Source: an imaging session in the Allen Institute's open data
# Running in front of a blank screen switches on a set of deep visual cortex cells

In this mouse, about one in six deep neurons of the primary visual cortex stepped up their activity when the animal ran in front of an empty grey screen. A few flickering spots were enough to hold those cells down, although the mouse ran faster during the spots. The spots engaged a different set of cells, which stayed active for minutes. Gratings, photographs, a film and darkness each had cells that favoured them as well.

A change of scene in this tissue therefore tended to exchange one small group of active cells for another. The animal's state shaped how strongly a group came on, and sometimes which one did. Near the end of the hour the eye camera abruptly lost the pupil, and for half a minute the cells behaved as if the screen had gone blank.

## The cells and the hour

The neurons lay 434 to 514 micrometres below the surface of the primary visual cortex, a depth that normally falls in layer 5. This layer is a main output of the cortex. Its pyramidal cells gather input from the layers above and send axons to other cortical areas, the striatum, the thalamus and the midbrain. The calcium indicator GCaMP6s was directed to excitatory cells, without distinguishing their targets.

Six planes were imaged six times a second in a four-month-old female mouse, head-fixed on a wheel with no task. Many neurons appeared in several planes, and the 311 detected outlines amounted to about 177 cells. The signal at this depth was faint, so isolated spikes were probably missed. "Activity" below means a cell's fluorescence above its own resting level and above that of the surrounding tissue. "Active" means clearly above noise.

The mouse saw five kinds of stimulus, each in two separate blocks: full-screen drifting gratings, gratings confined to a patch, sparse flickering spots, rapid sequences of photographs (12 in the first block, 118 in the second), and a film. A five-minute grey screen came once. She ran for most of the first quarter of an hour and in bouts during the grey screen. She then sat almost motionless for 33 minutes, and ran again for most of the last film block.

The usual visual responses were present. Of the 177 cells, 114 (64%) responded repeatably to moments of the film. Fifty-one (29%) distinguished the direction or stripe width of full-screen gratings, and 23 (13%) did so for the patch. Only about five had a receptive field, a small excitatory region of the screen, that the spots could map.

## 1. Each kind of scene favours its own set of cells

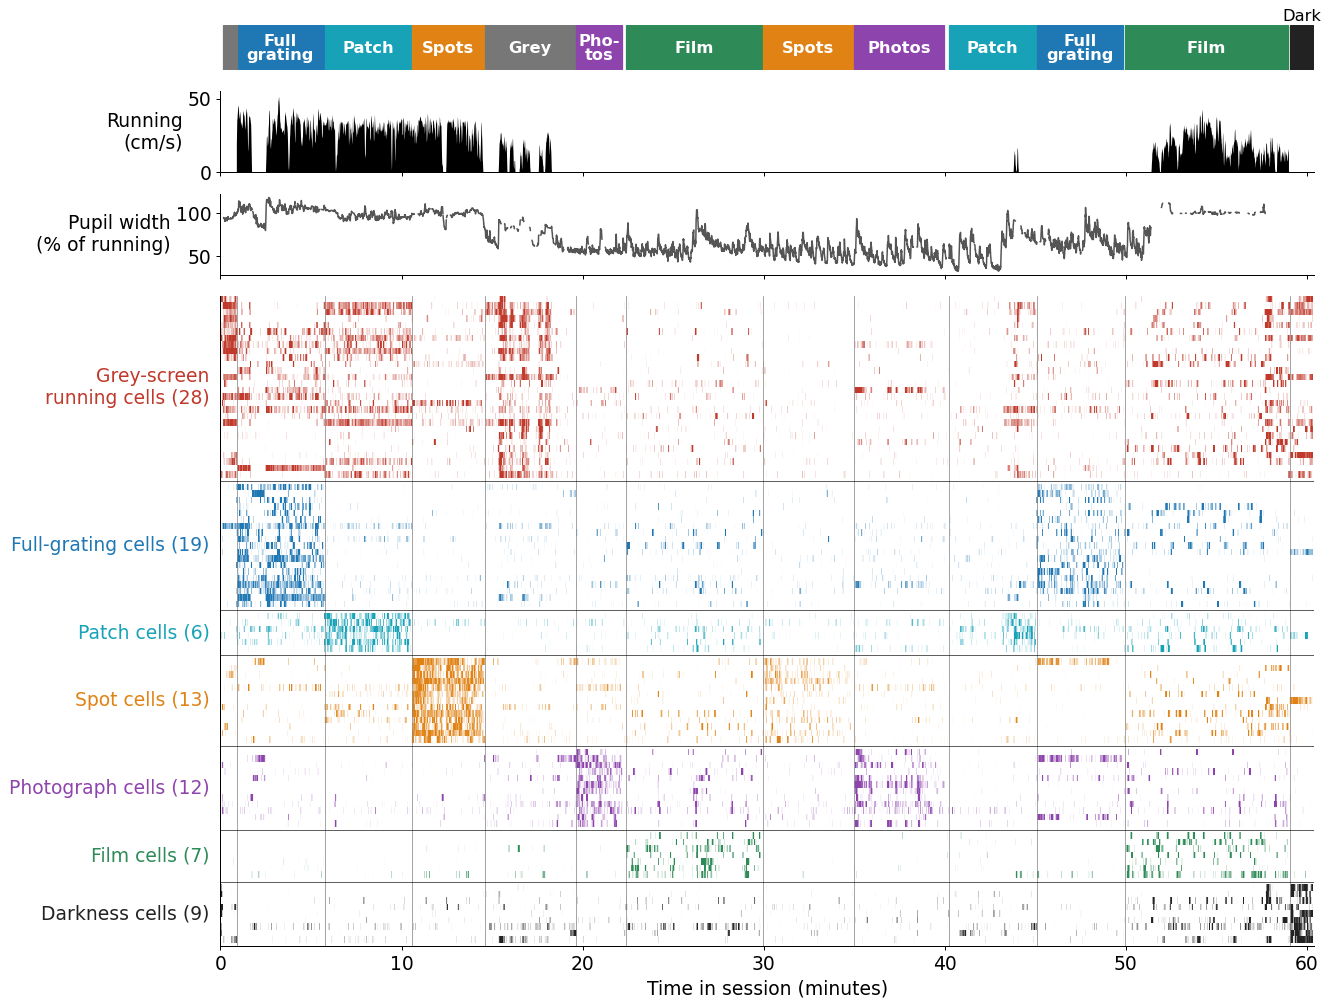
In the figure each row is one cell, and stronger colour means more activity. Four cells appear in two sets. The wheel was not recorded before the first stimulus or after the last.

Fifty-seven cells, about a third of the population, were on average at least twice as active in the first block of one stimulus as in the first block of any other, or on grey. Nineteen favoured full gratings, 13 spots, 12 photographs, seven the film and six the patch. The second blocks, 15 to 44 minutes later, gave an independent test. Of the 57 cells, 45 again favoured the same kind of stimulus, where chance would give 13. They did so even though the mouse had switched between running and rest for four of the five stimuli. The sets were intermingled in the tissue. Their preferences were not exclusive, and two thirds of the 57 responded to some moment of the film.

Three seconds of population activity from a second block identified the kind of stimulus 60% of the time, against 20% by chance. Most failures came with the spots and the patch, whose second showings found the mouse drowsy and the responses faint. Judged by its pattern alone, regardless of strength, the activity identified the stimulus over 70% of the time.

The spot cells were the most persistent. They came on within a second of the first spots and were typically active for 40% of that block, compared with essentially none of the grey period and 6% of the drowsy second block. Their activity halved over the first block's four minutes and ended within about a second of the last spot. The surrounding tissue showed no comparable plateau. Only four of the 13 had a mappable receptive field.

One possible explanation is that such cells pool many weak inputs across a wide region, so that some spot is nearly always driving them. The slow indicator would then smooth repeated responses into a plateau. Nothing here requires a cell to recognise a category. Preferences for size, contrast and rate of change could be enough to separate stimuli as different as these.

## 2. Running drives a set of cells that visual pattern holds down

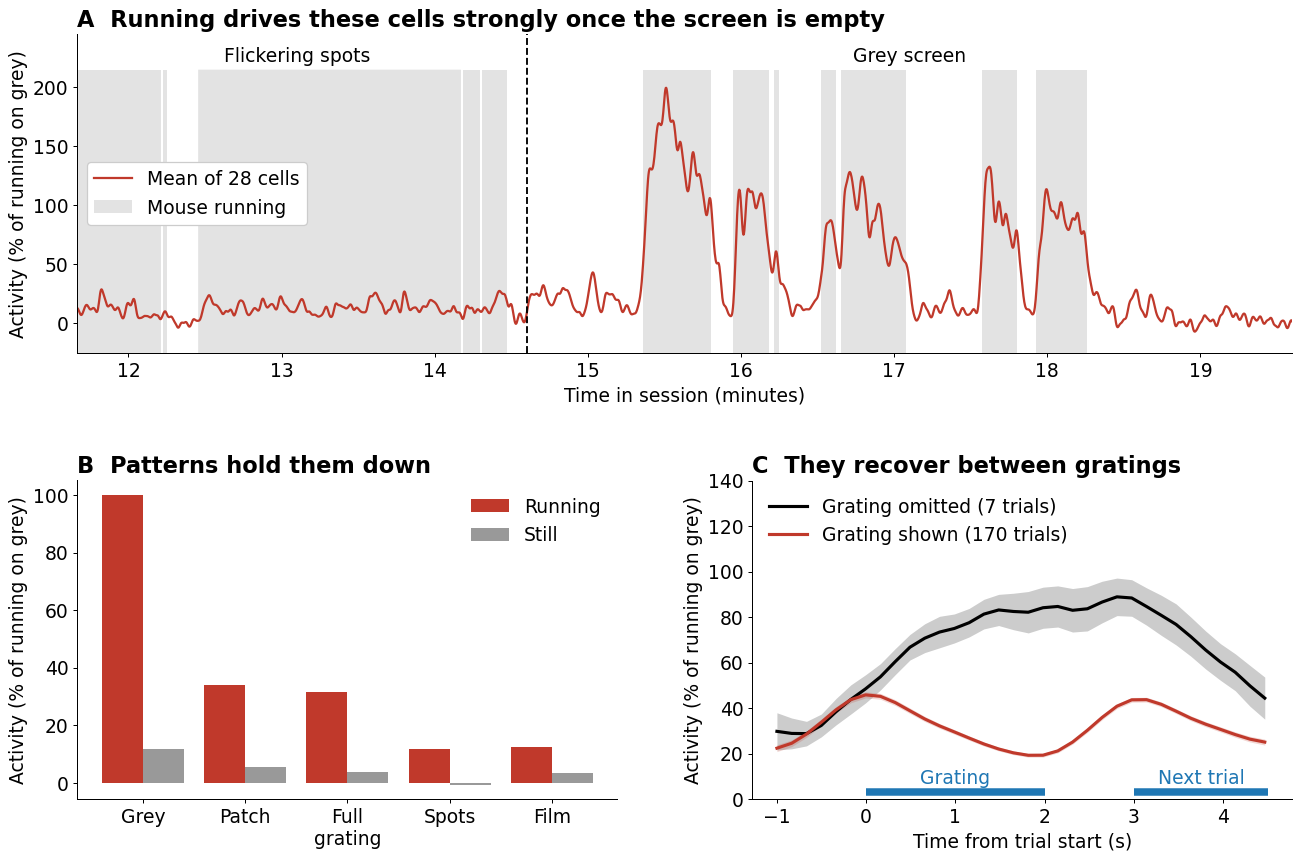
On the grey screen, 28 cells (16%) followed the bouts of running, where chance alignments gave no more than three. Their activity reached half its plateau about 0.6 seconds after the wheel began to turn, and it was roughly eight times higher during running than at rest. They differed widely in strength, with five cells supplying over half of the signal. Of 31 cells picked from the early bouts alone, all rose again in the later ones. The remaining cells, taken together, gained nothing from running on grey.

Pattern removed most of this activity. Relative to running on grey, the set reached 34% while the mouse ran during the patch blocks, 31% during full gratings, and 12% during either spots or film. Spots and film at least halved the activity of about nine in ten of these cells, whereas the patch did so for only half. The suppression remained when running speed was matched. Brain movement is an unlikely cause, because equally fast running with the film left the cells quiet. Cells visible in several planes also brightened in nearly all of them together, which a shift in focus would not produce.

The suppression worked from second to second. During each two-second grating the set sank on average from 46% to 19%, and it recovered in the one-second gap that followed. On seven running trials the grating was omitted, and activity climbed to 82% instead. The long grey screen appears to have been brighter than the grey between gratings, but these omissions show that the extra brightness was not needed.

The cells were not blind to pattern. Seventeen of the 28 had repeatable responses somewhere in the film, and about a quarter stayed active during full gratings. What pattern took away was most of the set's steady activity during running.

In other work, running raised the activity of upper-layer excitatory cells almost as much on a grey screen as with gratings (Pakan and colleagues, 2016). The surprise here is the suppression. Neurons suppressed by contrast classically make up 1 to 5% of cells in the visual pathway. In mouse visual cortex many are inhibitory VIP cells, which are also active during running, while layer 5 pyramidal cells and somatostatin interneurons mostly prefer high contrast (Millman and colleagues, 2020). Here a sizeable minority of deep, presumably excitatory cells resembled VIP cells instead.

A plausible circuit has a running signal exciting these cells while visually driven interneurons inhibit them. About six small spots at a time were enough, so any such inhibition is probably sensitive and widely pooled. The suppression could also be inherited from earlier in the pathway. The cells might even be reporting movement that lacks its expected visual consequences. This experiment cannot test that idea, because the wheel never controlled the screen.

## 3. Stopping brings in different cells

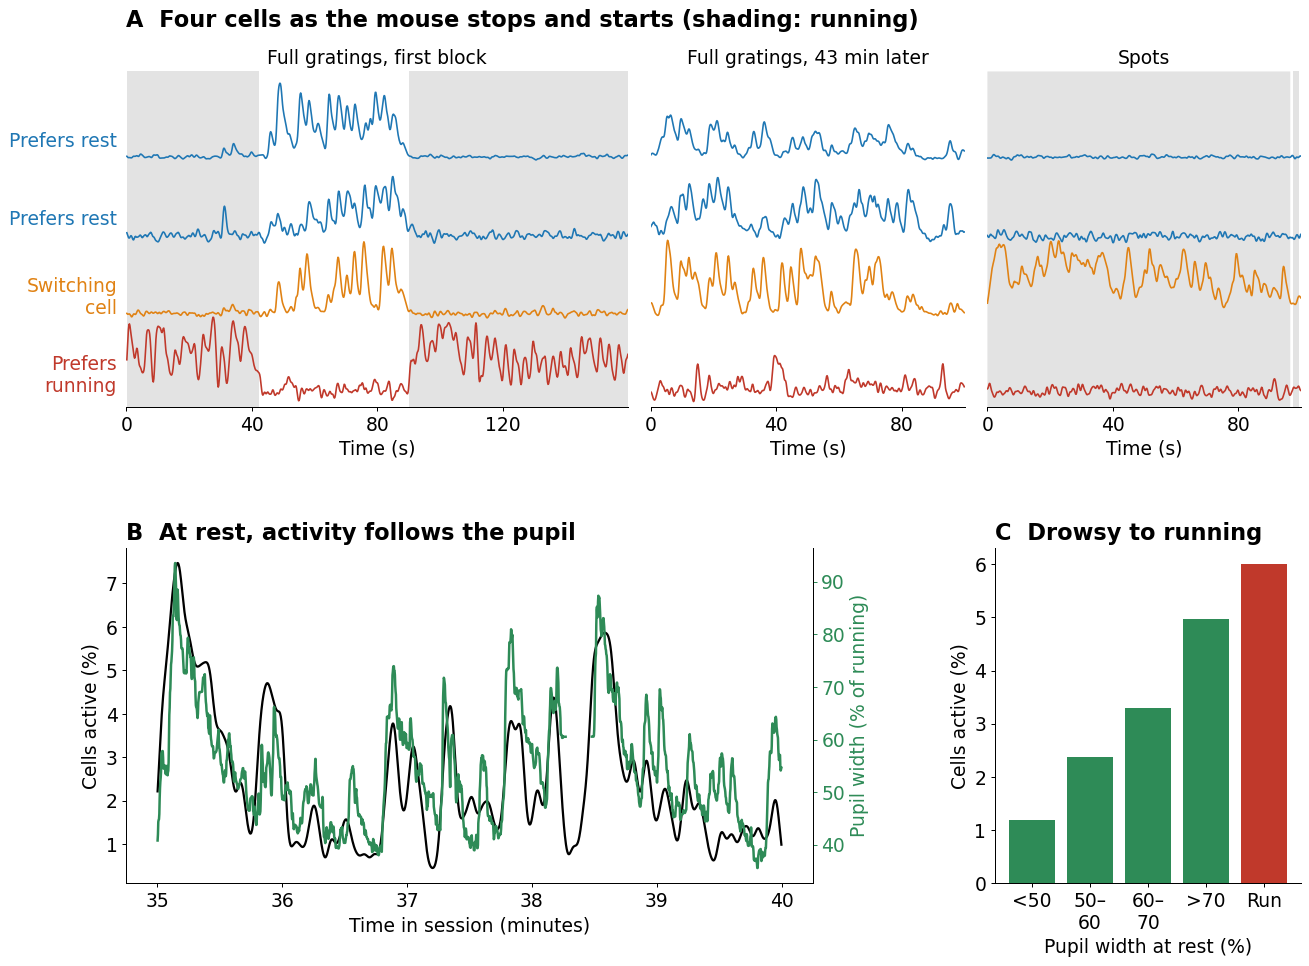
Early in the first grating block the mouse stopped for about 48 seconds. Her pupil remained wide, at 86% of its running width. Her gaze shifted, which should matter little for a full-screen grating. Eight cells switched on and six switched off (panel A shows examples). While she ran, the eight typically showed only 6% of the activity they reached in the pause. Five of the six that switched off were grey-screen running cells.

One pause is thin evidence, and chance alignments could yield up to six cells that seemed to switch on. But the exchange recurred 43 minutes later, when the mouse sat through the same gratings. All eight were again above their running level, typically at 62% of their level in the pause. All six of the others were again low, though in a generally weaker block.

The cells that came on in the pause were nearly silent during running whatever the screen showed, with one exception. In that cell, labelled the switching cell, running with gratings cut activity to 4% of its level in the pause. It was also silent when the mouse ran with the patch, the film or the grey screen. Yet it was active for about 90% of the first spot block, through which she mostly ran.

Running is known to recruit several classes of interneuron, on a grey screen as well as with gratings (Pakan and colleagues, 2016). A reasonable guess is that this inhibition silences the rest-preferring cells, and that spots drive the switching cell hard enough to escape it.

## 4. Drowsiness quietens the cells

During the long rest the pupil shrank to a median of 58% of its running width, and at times to under 40%. The eyelids narrowed by nearly a third. Quick shifts of gaze fell from about eight a minute to one or fewer, and the eye drifted slowly to one side as the pupil closed down.

The cells followed the pupil closely (panels B and C). With the pupil below half its running width, 1.2% of cells were active at any moment. With the pupil above 70%, and the mouse still motionless, 5.0% were active. Running raised this only to 6.0%. Most of the range of overall activity was therefore covered without a step being taken.

The relation held within each of the six resting blocks, with correlations of about 0.3 to 0.8, so it was not simply a change of stimulus or a fading signal. Population activity led the pupil by about 0.7 seconds. Fifty-nine cells rose with the pupil and 12 fell.

The patch cells changed greatly with this state. In the drowsy first three minutes of their second block they reached 14% of their earlier activity. The mouse then roused, and they returned to 68% even while she was still, although a large swing of gaze also moved the patch on her retina. Before she roused, the surrounding mesh of axons and dendrites carried slow waves, at 0.3 to 1 cycle per second, more than twice as large as afterwards. That link between waves and pupil was weak or absent in the other blocks.

Head-fixed mice often fall asleep during imaging (Turner and colleagues, 2020), and this one may have done so, but no electrical recording was made to confirm it. A likely cause of the decline is a withdrawal of arousal signals such as acetylcholine and noradrenaline. A smaller pupil, lowered lids and displaced gaze also change what reaches the retina, and their share cannot be separated here.

## 5. The film's representation strengthens but keeps its shape

The film played both at rest and during running. In the 114 cells that followed it, the repeatable part of the response was 1.8 times larger during running. The median correlation between showings rose from 0.17 to 0.39, and 96 of the cells became more reliable. The cells largely kept their favoured moments: allowing for noise, their time courses in the two states correlated at 0.79.

One second of activity located the moment in the two-minute film, to within a second, 61% of the time at rest and 80% during running. Chance was 2.5%. Arousal seemed to matter within rest too. For the same scenes, accuracy was 47% on the showing with the smallest pupil and 72% on the showing with the largest.

This is the familiar gain in visual responses with running, and it coexists with the exchanges of cells described above. Acetylcholine is a good candidate for it. Cholinergic axons in visual cortex signal locomotion, and stimulating them enlarges responses in layer 5 while leaving layer 2/3 responses unchanged (Yogesh and Keller, 2024). In this session the running showings also came later and with the eye wider open, so time and optics may contribute.

## 6. For half a minute the cells treated the film as a blank screen

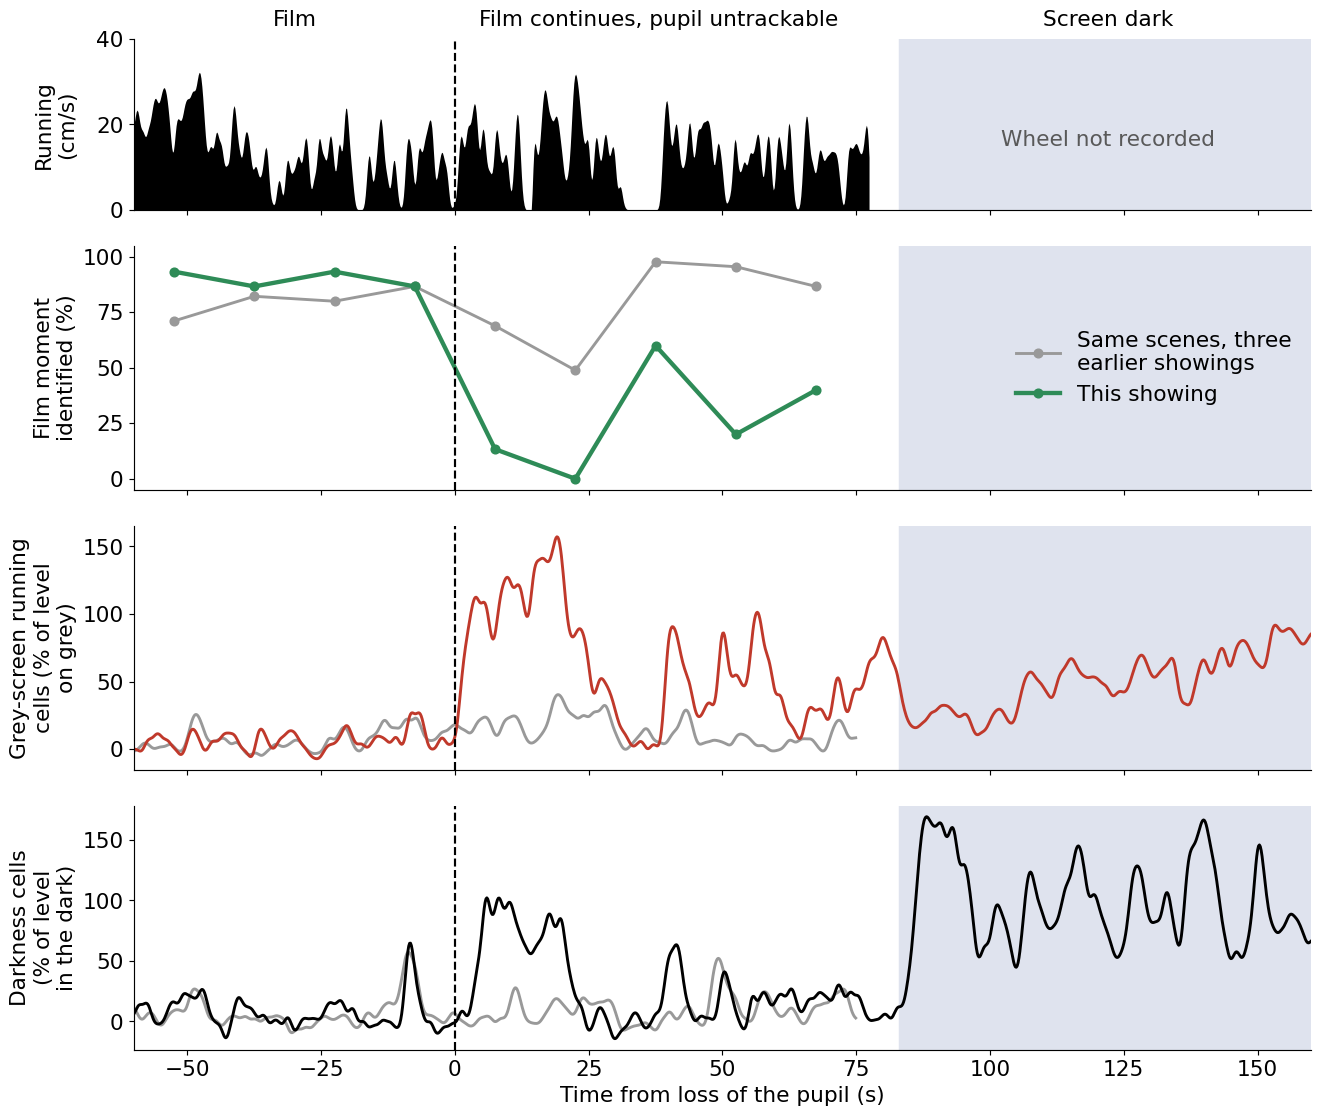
About 75 seconds before the film ended, the eye camera lost the pupil and scarcely found it again. The mouse kept running, apart from one stop of about seven seconds. Stray light from the screen confirms that the film kept playing.

Within a few seconds the grey-screen running cells came on. Over the next 25 seconds they averaged 109% of their level on grey, compared with 21 to 26% during the same scenes in three earlier showings (grey lines). The pattern of activity over all cells now resembled running on grey (correlation 0.85) and darkness (0.77) far more than running with the film (0.23). The film almost vanished from the population. For 30 seconds its moment could be identified only 7% of the time, against about 60% for those scenes before.

Recovery was only partial. Over the remaining 45 seconds the film's moment was identified 40% of the time, against over 90% before. The running cells fell silent when the mouse stopped, and returned to about half their level on grey when she ran again.

The simplest guess is that something covered the eye, such as tear fluid, and removed much of the pattern from the retinal image. The camera also lost the reflection from the cornea in most frames. If the guess is right, the accident repeated the grey-screen experiment some 40 minutes later, with many of the same cells responding. The cause was not observed, however, and a surge of arousal that widened the pupil beyond the tracker's range remains possible.

## 7. Darkness brings on cells that are quiet in the light

Imaging continued for about 75 seconds after the screen went dark, as judged from the drop in stray light. Nine cells became at least twice as active as in any regular lit condition. They were typically active for 57% of the dark period, against about 1% of the lit session. Their activity came in repeated surges to the end of the recording, so it was more than a brief response to the light going off.

The screen had also been dark for the first seven seconds of the recording, and five of the nine were active then too. As a group they also rose when the pupil was lost, which favours the idea that the eye was obscured.

Darkness also engaged the grey-screen running set, at about half its level during running on grey. That set supplied ten of the 20 most active cells in the dark, including the strongest. A dark field and an empty bright one thus shared many cells, and darkness added a few of its own.

The darkness cells may receive sustained input from the retinal pathways that signal darkness, or be released from inhibition that light maintains. The wheel was not recorded in either dark period, so a contribution from movement cannot be excluded.

This bears on the 29 cells (16%) that showed no response timed to any grating, spot, photograph or film moment. Nine of them belonged to the sets described above, and seven more followed the pupil. Only 13 cells, 7% of the population, showed none of these relations, and all but one of those had weaker signals than the typical cell.

## What the session suggests

These results come from one hour in one mouse, and from the cells bright and active enough to be detected. Within that sample, an empty screen kept 3% of cells active at a time while the mouse sat still and 8% while she ran, more than running with the film did (5%). The amount of activity said more about arousal than about whether there was anything to see. The information about the scene lay mainly in which cells were active.

If these sets project to different places, the targets of layer 5 could receive separate, sustained reports of conditions such as sparse flicker, darkness, or movement through a featureless view. That is a guess. Testing it would require knowing where each cell sends its axon.

